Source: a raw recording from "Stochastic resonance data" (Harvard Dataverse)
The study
The authors patch-clamp isolated rabbit sinoatrial node (heart pacemaker) cells in current clamp (perforated patch), inject sine-wave or noise currents of different amplitudes, and image calcium, to examine the role of noise in these cells.

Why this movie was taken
It is one of forty such recordings, some possibly repeat trials on one cell; it was not chosen for what it shows. White-noise current (listed amplitude 50 pA) is injected through the pipette at 10-20 s (frames 251-500); frames 1-250 are the cell's own baseline. No drug is listed. Top: calcium indicator fluorescence (dye not recorded), grey, fixed contrast, gamma 0.75. Bottom: same field as smoothed dF/F, black 0 to white 0.68, gamma 0.8, relative values only; the baseline is each pixel's slowly varying 25th percentile. Movement or focus shifts also show in dF/F. There are 500 frames of 40 ms, 0-20 s, each averaging 16 camera frames, binned 2x2, so faster events are blurred. Frame rate and stimulus timing are assumed: this recording has no voltage trace. Pixel size is unknown. The depositors may have filtered the stack in time; straight steps or a fine grid in the background are probably camera artefacts. Other cells or debris may be in view.

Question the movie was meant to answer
Does the calcium activity of the cell differ, in timing, size or location, between the baseline and the noise period?

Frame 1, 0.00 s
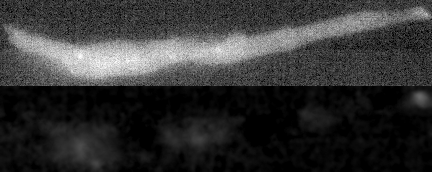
This is a single rabbit sinoatrial node cell, a pacemaker cell with a long spindle shape, here with a broad body, a short tapered end and a longer, thinner arm. In such cells, as known from other work, HCN channels and other membrane currents slowly depolarise the membrane during diastole. Meanwhile ryanodine receptors on the sarcoplasmic reticulum release small local puffs of calcium, which drive inward current through the sodium-calcium exchanger. When these processes reach threshold together, L-type channels open, an action potential fires and calcium rises throughout the cell; SERCA then refills the store and the exchanger exports the rest. Noise current injected from 10 s will jostle the membrane voltage, testing whether a cell that is silent, irregular or beating changes its calcium release.

At this moment the cell is not in a whole-cell transient. Calcium is only slightly above baseline in separate patches of the body and mid-length, with a more distinct, compact rise at the tip of the long arm. These are probably local releases or the uneven remnant of an earlier event, though movement of the thin tip could also produce its signal. The brighter body in raw fluorescence partly reflects thickness and dye content. One frame cannot reveal whether the cell is beating.

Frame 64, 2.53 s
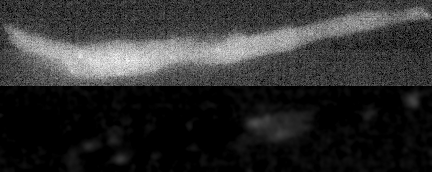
The cell is releasing calcium from its stores in scattered patches, with no whole-cell transient. By 0.40 s strong releases occupy mid-length and the short tapered end. The mid-length signal is strongest along both cell edges, fitting the ryanodine receptor clusters known to lie mainly beneath the membrane in these cells (PMC11592670). By 0.44-0.48 s a faint rise has joined them in the body and much of the arm, reaching just under half the cell. This may be a small shared depolarisation, or separate releases overlapping.

At 0.84 s a neighbouring patch forms a ring with a dim centre, as expected if release spreads outward while the receptors behind it are refractory. The body then fires the strongest local release of this interval, at one edge, at 0.92-0.96 s.

Release appears at the base of the long arm at 1.28 s and again by 2.3-2.5 s, suggesting that its store has refilled. The arm tip brightens at 2.08 s without obvious displacement, making local release more likely than movement. Without a voltage trace, subthreshold changes cannot be excluded, but no full transient occurs here.

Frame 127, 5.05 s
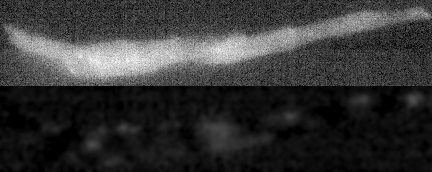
The cell keeps releasing calcium locally without recruiting the whole cell, and the strongest release of this interval comes from the body. At 3.81 s a site near one body edge ignites, peaks at 3.85 s, brightening the raw image, and fades by about 3.93 s without spreading along the cell. This is a regenerative release that stays local, probably because neighbouring receptors or stores were not ready.

A site at mid-length, where the body narrows toward the arm, releases repeatedly. It is active at 3.37, 3.69, 4.13, 4.65 and 5.01 s, so this stretch can release again after about 0.3-0.5 s; each release is weaker than the body's. At 5.05 s the signal there is the broader remnant of the 5.01 s release, as expected when calcium diffuses and SERCA and the exchanger remove it.

The arm and both tapered ends release weakly at different moments. A rabbit pacemaker cell beating normally, at 2-3 Hz, would have shown several whole-cell rises by now, so this cell is probably not firing. Small, disorganised local releases also mark non-firing pacemaker cells from guinea pig (PMC8063038).

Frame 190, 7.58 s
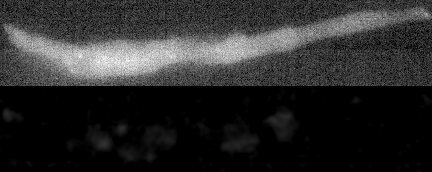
The cell produces its largest cell-wide calcium rise so far, though about half of its area is recruited and the peak is slow. Patches spread over both ends, the body and mid-length between 5.69 and 5.77 s. Mid-length and its junction with the body peak at about 5.81 s, and the body is last, igniting near one edge and peaking across its width at 5.89-5.93 s. The sequence fits a weak shared depolarisation that local stores amplify unequally, or releases recruiting one another; either way the body is a late amplifier rather than the origin. Signal spilling past the body edge is probably out-of-focus light.

The stretch between body and mid-length is dim by 5.89 s because its own earlier rise is already falling. The body clears by about 6.05 s, roughly 0.15 s after its peak, through SERCA, the exchanger and diffusion.

The arm tip releases at 7.01 s. At 7.41-7.45 s mid-length and the body brighten together, more weakly than at 5.89 s. The illumination drops by about 5% at 7.41 s, so the dimness at 7.58 s is partly optical. No full transient has occurred, so a non-firing cell still seems likely.

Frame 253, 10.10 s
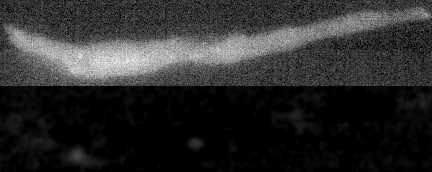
The cell again shows only weak, partial recruitment before falling back to local release. Patches at the short end, mid-length and arm tip are active at 8.02 s. At 8.38-8.46 s calcium is slightly raised in both ends, mid-length, arm and body at once, with hot spots covering about a fifth of the cell. It is weaker than the 5.9 s event, and by 8.82 s only faint patches remain. Such distant sites rising together may reflect a small shared depolarisation, though chance overlap of local releases is possible; nothing here resembles a full transient.

The outer arm then becomes the most active site. It releases at 9.02 s and again from 9.18 s, filling two adjacent sites by 9.26 s. The signal then moves inward along the arm while weakening, reaching its middle third by about 9.38-9.42 s, which fits a short calcium wave that fails as it travels. The faint patch nearer the body at 9.70 s comes too late and too weakly to be its front. At 10.10 s, about 0.1 s into the assumed noise period, the cell is quiet except for small releases at the body edge and near mid-length.

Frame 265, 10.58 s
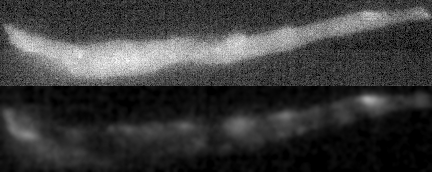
Calcium rises along most of the cell within about 40 ms, the first such recruitment in the assumed noise period. Before it, release moves among separate places: compact sites appear at the short end, body and mid-length by 10.18 s, the short end strengthens at 10.26 s, and at 10.38 s the body and mid-length are raised together before fading. This build-up is no larger than the partial events of the baseline. The cell is nearly quiet by 10.50-10.54 s apart from small releases, including one at the arm tip.

At 10.58 s the short end, mid-length, arm base and outer arm rise together, and over half the cell is recruited in one 40 ms step. This is too fast and too widespread for one ordinary calcium wave, so a shared depolarisation opening L-type channels is likely, though no voltage trace confirms it. The body has risen least so far, mostly along one edge, perhaps because it has just released.

The 8.42 s baseline event also touched both ends and the arm, but recruited far less of the cell even at its peak. That the injected current supplied the depolarisation is plausible, not shown.

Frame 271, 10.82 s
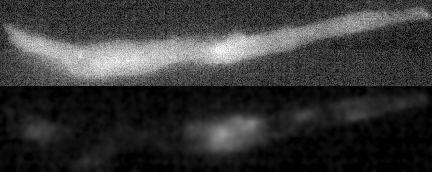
The cell completes its first whole-cell calcium rise, and one mid-length site turns it into a much larger local release. By 10.62 s nearly all of the cell is recruited: the body has joined both ends and the arm, first more strongly along its edges, as expected if depolarisation opens L-type channels and triggers receptors beneath the membrane. The outer arm amplifies the rise at the same moment.

The mid-length site ignites at one edge at 10.62 s, extends along it toward the body by 10.66 s, and stays high at both edges at 10.70 s while the rest of the cell falls. Probably a well-filled store sustains regenerative release there. The short end releases separately, peaking at 10.74 s, and by 10.82 s clearance leaves mainly a mid-length remnant.

Nothing in the baseline matches this: the largest event there recruited about half of the cell and reached less than half of this mean calcium rise. The cell has therefore changed from partial, local release to whole-cell recruitment about 0.6 s into the assumed noise period. The timing makes the current a likely trigger, though one event without voltage cannot exclude spontaneous firing.

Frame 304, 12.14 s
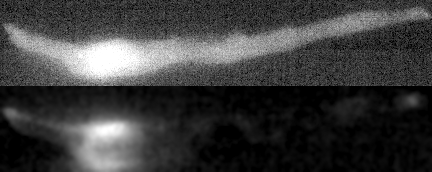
The cell is switching between shared recruitment, near-complete quiet and very large local release. The mid-length release has shrunk to compact remnants by 11.06 s. A weak rise at 11.14 s is followed by a strong release in the short end at 11.18-11.22 s, and at 11.26 s calcium is raised together in both ends, along the body edge and in the arm, though only a little over half the cell is recruited. By 11.46 s almost every site is silent, as expected if SERCA and the exchanger have cleared calcium while receptors recover together.

Separate sites fire at 11.70 s, notably one body edge and mid-length. They are followed at 11.82 s by a shared rise reaching about nine tenths of the cell, strongest in the short end and where the body meets mid-length. Quiet returns by 11.94 s.

At 12.06 s weak calcium appears over more than half the cell within one 40 ms step, and the body turns it into a very large release by 12.10-12.14 s while most other regions fall. This looks like regenerative release from a well-filled store, triggered by a partial depolarisation. The body also released strongly during baseline, so the site is not new.

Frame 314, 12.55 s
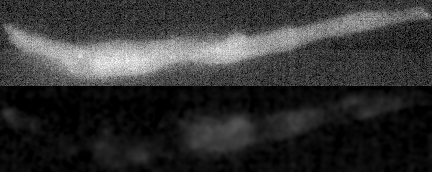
The cell follows its large body release with another whole-cell calcium rise, which again ignites the mid-length site. The body release stays confined: it is strongest at one edge, then by 12.22 s at the opposite edge, and fades by 12.26 s while most of the cell is quiet. At 12.34 s the short end and arm base lead, and calcium is up in both ends, body, mid-length and arm, so a shared depolarisation is likely. Exchanger current from the body release could have helped trigger it, but so could injected noise or the cell's own pacemaking.

Different regions amplify this shared signal differently. The recently active body rises only modestly, whereas mid-length, quiet beforehand, releases most strongly at 12.42 s, consistent with a better-filled store and recovered receptors. In the short end, the hot spot shifts outward toward the tip between 12.34 and 12.42 s, suggesting a brief wave. By 12.55 s clearance leaves weak remnants at mid-length and in the arm. Mid-length also amplified the 10.6 s rise and, much more weakly, the partial baseline event at 0.4 s, so the site was available before the noise; what is new is the whole-cell rise that triggers it.

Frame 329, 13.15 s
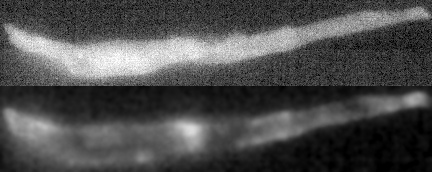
The cell goes from almost complete quiet to another whole-cell calcium rise, but its local build-up collapses first. At 12.67 s only specks remain, as expected after SERCA and the exchanger have cleared calcium. Small releases come and go at mid-length by 12.75 s and in the body by 12.83 s. At 12.87-12.91 s the body and arm base release together with fainter signal elsewhere, a partial recruitment of nearly half the cell. This fades, and by 12.99-13.03 s the cell is almost silent again.

From there, patches span both ends, body and arm at 13.07 s, most of the cell is raised at 13.11 s, and calcium is high along all of it by 13.15 s. Store release can drive exchanger current toward threshold in pacemaker cells, but here the sites were quiet just before the rise, so a membrane depolarisation, from noise or pacemaking, fits at least as well. The 13.07 s patches could be its first effect.

A patch where the body meets mid-length strengthens and moves toward the arm between 13.07 and 13.15 s, probably a short wave. The adjoining mid-length, which dominated at 12.42 s, responds weakly, perhaps still partly depleted or refractory.

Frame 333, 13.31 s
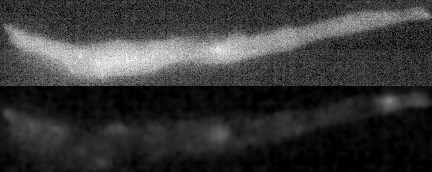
The cell ends its shared calcium rise quickly and returns to local release. At 13.19 s calcium is still high along the cell, and the short end has developed its own hot spot, so local receptors there amplify the rise slightly later than elsewhere. The patch where the body meets mid-length evens out across the cell's width but barely advances toward the arm, so the short wave suggested earlier seems to have stalled. By 13.23 s calcium is falling almost everywhere and by 13.27 s most of the cell is dim. SERCA and the exchanger, helped by diffusion, probably clear it once triggered release stops.

The outer arm keeps a compact signal through this fall, and it sharpens at 13.31 s, suggesting continued or renewed release. A new small release also appears at mid-length, in the stretch that joined the shared rise late and weakly. Its receptors and store can therefore support some release by now, perhaps because they were spared, although full refilling is not shown.

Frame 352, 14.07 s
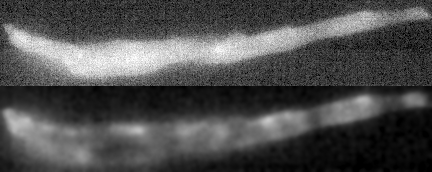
The cell clears calcium, passes through scattered local release and then fires another shared rise out of near-silence. By 13.43 s little remains outside mid-length and the arm. Small sites appear in the short end and along the arm at 13.51 s. At 13.75-13.79 s patches light across the short end, body, mid-length and arm, covering about a quarter of the cell, then fade. At 13.95-13.99 s the cell is almost quiet except for a faint mid-length crescent, possibly the front of a failing wave.

By 14.03 s about half the cell is raised and by 14.07 s calcium is high in both ends, body, mid-length and arm, within 80 ms. Such speed again suggests shared depolarisation opening L-type channels. The two frames before it show almost no local release, so membrane pacemaking or injected noise probably supplied the final push.

Two dim gaps, in the outer arm and body, may mark local depletion or refractory receptors. The larger shared rises since 10.6 s have come roughly 0.6-1.2 s apart, slow and irregular firing with no counterpart in the baseline.

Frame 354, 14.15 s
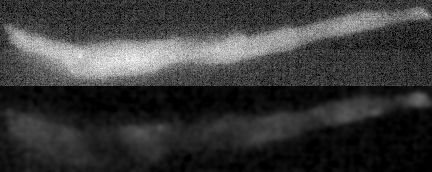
The cell ends this shared calcium rise within about 80 ms, and no site turns it into a large, prolonged local release. By 14.11 s calcium is falling in both ends, the body and mid-length, and the sharp hot spots in the short end have blurred into an even glow. L-type entry and triggered release have probably stopped, leaving diffusion to smooth calcium while SERCA and the exchanger remove it. The dim gap in the arm also evens out as its neighbours fall, consistent with diffusion, although the body gap remains.

The arm tip behaves differently: it brightens further at 14.11 s, then weakens by 14.15 s, so its local release probably peaks a little later. The body edge and arm base also fade more slowly than their surroundings. By 14.15 s only weak remnants persist, mainly in the body, arm and tip. Mid-length amplified the 10.6 and 12.4 s rises but not this one, so local amplification varies even within the noise period.

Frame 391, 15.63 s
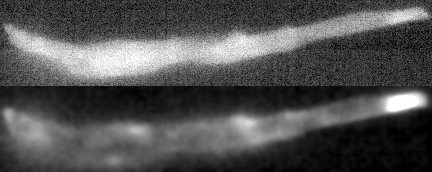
The cell alternates large local releases with shared calcium rises, and the last of these is amplified hugely by the outermost arm. Mid-length ignites at 14.39 s, peaks at 14.43 s and stays up as the body edge fires a very large release at 14.51-14.55 s. Most of the cell stays low, so these look like regenerative store releases rather than a shared transient. After a near-quiet frame, calcium is up along almost the whole cell at 14.75 s, strongest at the arm base. Mid-length, having just released, responds weakly. A smaller, more even shared rise follows at 15.11 s, only 0.36 s later, when stores may be incompletely refilled. Compact sites then fire, including mid-length at 15.43 s, and fade by about 15.5 s.

At 15.55 s two outer-arm sites light, and by 15.59-15.63 s calcium is up from end to end while the outermost arm far exceeds the rest and brightens in raw fluorescence without obvious displacement. Regenerative release from a well-filled store is likely. The outer arm also released during baseline, so the size is new here, not the location. Injected noise is a plausible source of the shared depolarisations, but voltage is missing.

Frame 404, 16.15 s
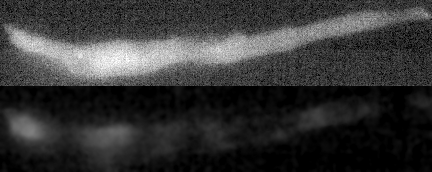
The cell clears its calcium, falls almost silent, then fires another shared rise about 0.4 s after the last, amplified this time by the short end and body. By 15.71 s most of the cell has dimmed, while the outer arm and a band on the arm side of mid-length are still releasing or clearing late. At 15.87 s hardly any site is active, and by 15.95 s only small sites in the short end, body and arm have appeared, so no strong local build-up precedes the rise.

By 15.99 s patches span the whole cell, too quickly for one ordinary wave. The short end dominates, and its hot spot shifts toward the tip by 16.07 s, as it did at 12.4 s, suggesting a repeated short wave. One body edge ignites later, at 16.03 s, probably as local regenerative release. Much of the outer-arm stretch that released massively, and mid-length too, respond weakly, consistent with depletion or refractoriness, although the extreme tip fires briefly. By 16.15 s weak remnants persist.

The last four shared rises have come 0.36-0.52 s apart, faster than before 14.1 s; noise or intrinsic pacemaking could have shortened the spacing.

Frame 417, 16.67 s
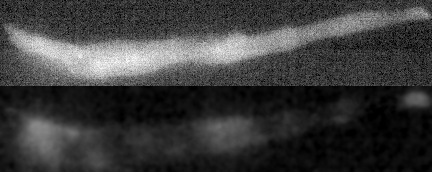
The cell rebuilds from near-silence through scattered store release to another shared calcium rise, and this one shows most clearly calcium rising beneath the membrane first. Hardly any site is active at 16.23 and 16.31 s. By 16.43 s small releases dot both ends, one body edge, mid-length and the arm, which could supply exchanger current toward threshold, though they may already reflect early depolarisation or noise.

At 16.51 s calcium outlines the body and mid-length along both edges, with a dimmer core. This fits L-type entry triggering peripheral ryanodine receptors, although dF/F may understate the thick core. By 16.59 s the rims blur inward as calcium diffuses or release spreads. Mid-length and the short end's base then amplify strongly. The outer arm, mostly dim in the last rise, has a hot spot at 16.51 s, suggesting local recovery; the tip brightens as this fades, through a short wave or separate release.

By 16.67 s remnants persist at these late sites. Shared rises have now come 0.36-0.52 s apart since 14.75 s, a run of faster but still irregular firing, with noise unproven as the cause.

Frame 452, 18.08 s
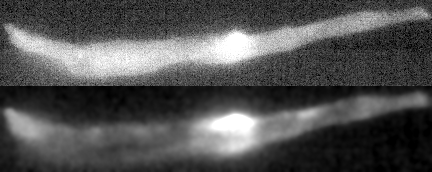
The cell fires a body-dominated shared rise, a weaker one close behind, then falls silent and fires a third that mid-length turns into a very large local release. From 17.15 s mid-length leads, and by 17.23 s calcium is raised along most of the cell while one body edge releases strongly. Mid-length, which amplified the 16.5 s rise, soon fades. The glow at 17.39 s lies in the dip before a second, smaller rise at 17.43 s, perhaps a partial depolarisation or one that found depleted stores. From about 17.6 to 17.8 s nearly every site is silent.

Small releases return in the body, its junction with mid-length and the arm base at 17.84 s. The outer arm then releases strongly at 17.88-17.92 s. By 17.96 s the arm, mid-length and short end are all rising, too fast for a wave from the arm tip alone, though exchanger current from that release could have helped. The short end strengthens at 18.04 s, the body stays weak, and by 18.08 s mid-length far outshines everything. Its strongest edge saturates the display, fitting regenerative release from clustered receptors after a long rest. Mid-length was already a baseline releaser, so noise has not created the site.

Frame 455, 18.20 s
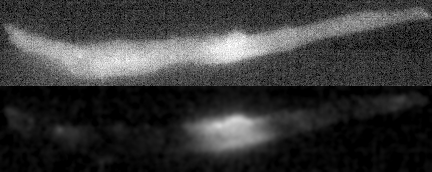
The cell clears its shared calcium rise within about 0.1 s, while mid-length keeps releasing and then fades on its own schedule. Both ends, the body and the arm are already dimming by 18.12 s. Over the same step the mid-length release still grows: it extends along its leading edge in both directions, and the opposite edge ignites. Calcium released at one edge probably recruits neighbouring ryanodine receptors as a short wave, although saturation hides the exact peak.

By 18.16 s this spread has nearly stopped, and by 18.20 s the site is dimmer and more even across the cell's width, as expected when release ends, calcium diffuses and SERCA and the exchanger remove it. The wave does not invade the body or arm, perhaps because receptors there are refractory after the shared rise.

A small focus in the body near the short end appears nearer that end at 18.20 s than at 18.16 s, suggesting a weak wave or two neighbouring releases.

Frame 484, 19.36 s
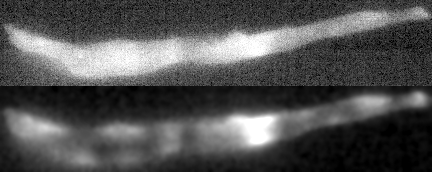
The cell clears its mid-length release and fires three further rises, the last with another very large release toward the arm. At 18.40 s a compact site ignites where mid-length meets the arm base, and by 18.48 s weaker calcium covers over half the cell. At 18.68-18.72 s a modest, unusually even rise recruits nearly all of it. No site amplifies this one strongly, probably because local stores or receptors have not recovered 0.6 s after the 18.1 s release. By 18.76 s it is fading, and almost every site is quiet at 18.96 s.

Small releases dot the body, mid-length and outer arm at 19.16 s, a weak build-up that could have contributed exchanger current. At 19.32 s calcium rises from end to end within about one frame, and mid-length is already the strongest region. By 19.36 s the hottest site has moved toward the arm, where it saturates, more broadly at both edges than in the core, as expected if peripheral receptors recruit the interior. A short wave from mid-length is likely. The stretch that dominated at 18.08 s therefore does release strongly again, 1.2 s later, and the arm side joins it. Noise remains unproven as the trigger.

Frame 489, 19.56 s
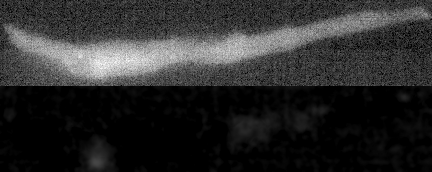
The cell ends the shared calcium rise and, about 0.1 s later, the large release on the arm side of mid-length too. Both ends, the body and the arm are already falling at 19.40 s, but this site stays saturated and its narrow core fills in, so receptors there probably keep releasing, recruited from the two edges. By 19.44 s the edges outlast the core, fitting dense receptor clusters beneath the membrane. At 19.48 s the site is dimmer and more even as calcium diffuses and SERCA and the exchanger remove it, and by 19.56 s it is almost gone. The release never invades the arm or body, perhaps because receptors there are refractory.

A weak focus in the body, first seen at 19.44 s, shifts across its width to one edge by 19.56 s, suggesting a small wave or neighbouring releases firing in turn. Otherwise the cell is nearly silent. Whole-cell rises thus persist late in the noise period, whereas the baseline had none, so the pattern has lasted more than 9 s rather than being a brief response to the start of the current.

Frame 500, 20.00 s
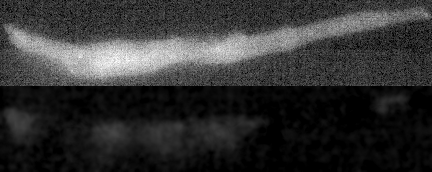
The cell goes from near-silence at 19.64 s to widespread, patchy release at 19.72-19.76 s covering about a third of it, then to a stronger shared rise peaking at 19.92 s. Less than 0.2 s apart, these would be unusually close for two full action potentials, so the weaker first event may be a partial or subthreshold depolarisation, perhaps noise-driven. Between them, compact sites fire in the body, mid-length and arm base, and could add exchanger current.

At 19.92 s the body's junction with mid-length and the short end amplify the rise most. The stretch that released massively at 19.36 s responds weakly, suggesting incomplete recovery. By 20.00 s weak remnants persist, mainly in the short end, body, mid-length and outer arm.

Overall, the same regions release in both periods, but their coordination differs. The baseline had only local releases and weak partial rises, whereas about fifteen rises in the noise period recruited most of the cell. The change begins about 0.6 s after the assumed start of the current, which makes the current a likely cause; one trial without voltage cannot prove it.

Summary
This rabbit pacemaker cell releases calcium in two ways: locally, where ryanodine receptors open in separate patches, and along its whole length, probably when depolarisation opens L-type channels. During baseline it does almost only the first. Local releases flicker along the cell, the strongest in the body at 0.96 and 3.85 s, and weak partial rises appear at 0.44, 5.8-5.9 and 8.42 s. The largest of these reaches about half the cell. Small, disorganised releases of this kind are known from non-firing guinea-pig pacemaker cells (PMC8063038).

From 10.6 s the cell shows shared rises, at 10.62, 11.82, 12.38, 13.19, 14.07, 14.75, 15.11, 15.63, 16.03, 16.55, 17.23, 18.08, 18.72, 19.36 and 19.92 s, with weaker ones at 11.26, 12.06, 17.43 and 18.48 s. Most spread in about 0.1 s, too fast for one ordinary calcium wave, and fall by half within about 0.1 s, probably through SERCA, the sodium-calcium exchanger and diffusion. Many start from near-silence; others follow local release, as at 17.88 s in the outer arm. Some sites prolong a rise into a very large release: mid-length at 10.66 and 18.1 s, the body at 12.1 s, the outer arm at 15.63 s, the short end at 16.03 s, and the arm side of mid-length at 19.36 s. At 14.4-14.55 s mid-length and the body release strongly without a shared rise.

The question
Yes, in timing and size; little in location. With every frame measured, no baseline frame has more than about 55% of the cell above a fixed dF/F level, whereas the fifteen rises listed first recruit 78-100%. The largest mean rise is about 2.5 times the baseline maximum, and raw fluorescence peaks higher too, so the display baseline does not create the difference. Distant regions rise and fall together far more (mean correlation between regions about 0.75, against 0.4). The rises are irregular, 0.36-1.2 s apart. Both ends, body, mid-length and arm release in both periods, and the dominant site changes from event to event.

The change begins about 0.6 s after the assumed start of the current and lasts to the end, so noise is a likely cause. It is not proven: this is one trial, without voltage, with assumed timing. Three other recordings given the same listed current (603, 610, 618) already beat during baseline and show no such switch, so it may depend on the cell being quiet beforehand. A 5% light drop at 7.4 s precedes the change and does not explain it.

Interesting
First, mid-length seems to need rest. It amplified shared rises strongly only when 0.9 s or more had passed since its last large release (12.38, 15.63, 16.55, 18.08, 19.36 s), and weakly at every rise within about 0.8 s (13.19, 14.75, 15.11, 16.03, 17.23, 18.72, 19.92 s). Rest is not sufficient, since it responded only modestly at 11.82 and 14.07 s. Store depletion or receptor refractoriness could explain this; I am fairly sure of the pattern, less of the cause. Imaging store calcium would test it.

Second, calcium outlines the edges before the core at 16.51-16.59 s, and the core fills later at 19.36-19.40 s. This suggests that receptors beneath the membrane recruit the interior. I am moderately sure, since cell thickness affects dF/F; fast confocal line scans across the cell, with receptor staining, would test it.

Third, closely spaced pairs (14.75 and 15.11, 17.23 and 17.43, 19.76 and 19.92 s) contain a weaker member, which may be a subthreshold depolarisation that still triggers release, or a full one meeting depleted stores. I am unsure; simultaneous voltage recording, repeated identical noise and L-type block would separate them.

